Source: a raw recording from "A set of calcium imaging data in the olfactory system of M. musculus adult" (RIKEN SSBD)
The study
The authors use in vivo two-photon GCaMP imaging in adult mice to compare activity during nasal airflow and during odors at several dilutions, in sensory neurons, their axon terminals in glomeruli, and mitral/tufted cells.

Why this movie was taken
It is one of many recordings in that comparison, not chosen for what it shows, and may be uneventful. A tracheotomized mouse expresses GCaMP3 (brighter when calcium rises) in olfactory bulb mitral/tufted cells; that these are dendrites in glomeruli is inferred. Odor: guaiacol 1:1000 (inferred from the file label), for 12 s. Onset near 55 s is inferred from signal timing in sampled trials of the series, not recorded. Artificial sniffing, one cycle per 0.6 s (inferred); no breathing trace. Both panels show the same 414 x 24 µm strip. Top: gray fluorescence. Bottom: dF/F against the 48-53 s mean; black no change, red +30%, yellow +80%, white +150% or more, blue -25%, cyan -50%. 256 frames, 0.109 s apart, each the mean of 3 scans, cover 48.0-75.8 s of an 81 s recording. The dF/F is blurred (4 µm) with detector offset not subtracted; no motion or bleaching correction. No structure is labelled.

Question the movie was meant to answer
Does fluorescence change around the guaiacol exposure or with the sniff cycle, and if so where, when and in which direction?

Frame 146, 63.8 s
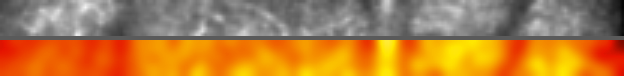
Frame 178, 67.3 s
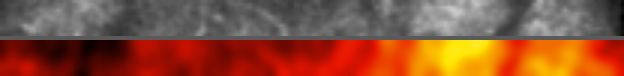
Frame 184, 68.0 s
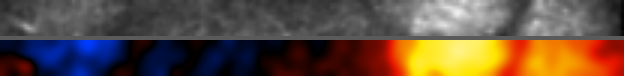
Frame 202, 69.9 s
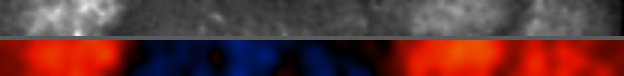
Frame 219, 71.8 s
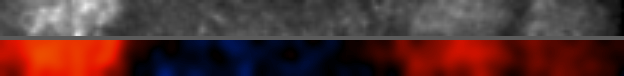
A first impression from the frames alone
Late tuft gains calcium at the inferred odor offset while its neighbours go silent. Seen: from 66.9 to 68.0 s the late tuft climbs from about 53% to 93% above rest, well past its recent sniff peaks and its mean of about 62%. Over the same time the end tuft falls to about 11% below rest and the middle stretch to about rest. The far tuft shares the late tuft's sniff phase but only holds at 50-60%, so the rise is not a general feature of that phase group. A similar exchange occurs near onset, when the late tuft climbs as the early tufts fall (56.1-56.4 s). My notes report the same sequence in three repeats. Known: odor offset can excite some output neurons, and glomeruli interact through local interneurons. Inference: release from lateral inhibition by the early glomeruli, a true off response in the sensory input, or falling odor concentration relieving a high-dose block. The last predicts a rise during clearance and is rarely considered.

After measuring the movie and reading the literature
A smell-driven glomerulus brightens when the odor stops
In four of four recordings of one spot in a mouse's smell center, one relay station gained calcium for about a second as a 12-second odor ended and its neighbors fell to rest, with most of the gain at the moment in the sniff when those neighbors had been most active; the cause is untested.

The cause is untested: nothing here measured or altered inhibition, sensory input or odor concentration. What follows separates what is seen from what is inferred.

Each glomerulus collects input from one receptor type, and mitral/tufted cells carry its output. Guaiacol drives an early group (end tuft, middle stretch) and a late pair (late and far tufts) about half a sniff cycle apart.

Seen: the late tuft brightens as the odor ends. In the main movie it climbs from 54 to 95% while the end tuft drops to -11% and the middle stretch to rest. In 4 of 4 recordings the rise (+41 to +50 points) exceeds every other one-second rise measured in the established odor response (at most 34). The peak clearly beats recent sniff peaks in 3 of 4. Raw brightness shows the gain in one sharply outlined glomerulus, without in-plane shift or saturation. Frame averaging, blur and excerpting could not raise one region while its neighbors fall.

Seen, exploratory: the added drive is uneven across the sniff. At the phase where the early group had peaked, estimated late-tuft drive rises 1.5- to 2.1-fold, 4 of 4. The opposite phase also rises, by 8-24%. About 75-83% of the gain lies at the early phase. Synthetic traces with an unchanged dip give no such rise. The far tuft's dip shallows only slightly, above its earlier range in 3 of 4 (in one by a single unit), while its opposite phase falls.

Inferred: persisting sensory drive plus lifted sniff-timed inhibition, about 40%. A coupling fitted during odor predicts the direction in 4 of 4 and the one-second mean well (231 against 241). Several measurements speak against it. The fit under-predicts the first cycle in 3 of 4 and then mostly over-predicts. Drive overshoots its normal opposite-phase level in 3 of 4, so losing a dip cannot be everything. The far tuft is over-predicted in 4 of 4. Slow coupling has inconsistent sign, and before odor the groups vary together. Plain anti-phase rhythms would give the same negative coefficient.

An input-side change (about 30%), a central decrement response (about 18%) and a phase shift (about 9%) remain open. A simple high-dose block is disfavored by the slow onset.

Nearest known: earlier glomeruli suppress cells of later ones (PMC12236928). Off and decrement responses are also known (PMC4219419; PMC6397952). Left as new is only the phase-concentrated offset rise, in one glomerulus of one field. The source paper could not be read. This is a repeatable new case of a known kind, with mechanism undecided.

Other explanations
1. Change in the sensory input itself (receptor off response, or relief of high-dose block or antagonism as odor clears), about 30%. For: drive rises at both phases and overshoots in 3 of 4; one glomerulus is favored. Against: a simple dose block predicts a transient as concentration rises at onset, whereas the late tuft rises slowly, with half-rise at 56.2-56.7 s, 0.5-1.1 s after the early tufts; fast odor rise or slow adaptation could hide it. Untested.

2. Concentration-decrement or off response made centrally (cortical feedback, cell rebound), about 18%. For: decrement-selective M/T cells exist (PMC6397952), and the overshoot fits. Against: nothing here specifically favors it; the late cells are already strongly active. Untested.

3. Sniff-phase change or airflow disturbance at valve switching, about 9%. For: late-to-end phase shifts from 0.48-0.50 to 0.47-0.65 cycles after offset, which could move drive into the old dip. Against: end-tuft sniff timing stays nearly unbroken in recordings 1-3, and the cycle mean rises too. Not excluded.

4. Imaging or processing artefact, <3%. The raw-gray map shows the gain. Enlargement, 3-scan averaging and blur cannot make one region rise while neighbors fall. The drive estimate was tested on synthetic 3-scan-averaged traces: with an unchanged dip it gives no rise (dip 154-163, maximum 77 before and 78 after); with the dip removed, dip-phase drive goes from 158 to 240. Missing offset subtraction changes percentages, not directions. The 28-s excerpt covers the event, so cutting did not create it.

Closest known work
NEAREST: PMC12236928 (opened by keyword): MTCs of later-activated glomeruli are suppressed by earlier-activated ones, for more than 180 ms. Same: direction early to late. Differs: suppression by adding stimuli; no offset rise in the passages read. Left as new: only the description of an offset rise concentrated at the early group's sniff phase; its cause is untested.

PMC11908152 (opened by keyword): many MTC glomeruli fall at high concentration, explained by interglomerular inhibition, most common with high-affinity input. Differs: static concentrations; no offset passages found.

PMC6397952 (opened by keyword): some M/T cells respond to concentration decrements; mechanism open. Differs: single units, no glomerular neighbors.

PMC4219419 (opened by keyword): mitral cells occasionally show off responses; none in almost 1000 tufted cell-odor pairs. Differs: single cells.

PMC3578271 (opened by keyword): OFF responses in juxtaglomerular neurons that track stimulus duration. Differs: local cells.

PMC8059884 (opened by keyword): some glutamate inputs to M/T dendrites return slowly after offset. Same: supports persisting drive. No offset rise in the passages read.

PMC6367436 (opened by keyword): strong lateral inhibition is scarce, about 5% of surrounding glomeruli. Weakens a general account.

PMC3610170 (opened by keyword): apparent offset responses can come from sniff bursts in awake mice; artificial sniffing makes that unlikely here.

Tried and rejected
My earlier draft said opposite-phase drive "changes little". It had compared with a cycle already past the last early peak; against five earlier cycles the late tuft rises by 8-24% there, so the claim was dropped. The draft also called the model's size prediction a success; cycle by cycle it is not.

Regression of frame-to-frame change on early-tuft dF/F gave wrong-signed or unstable coefficients and failed to predict the rise. Regressing drive on dF/F was phase-ambiguous: lag 2 fits as excitation (r2 0.68), lag 4 as inhibition (r2 0.73). Drive on both sides gave the zero-lag fit, chosen after those failures, so exploratory. Using the end tuft as regressor gives similar results. The synthetic printout was cut off after the values quoted.

The first motion script failed and was replaced. Recording 4 was not in the list. A bright streak at the end tuft's edge mostly stays up about 1 s longer than its surround; not pursued.

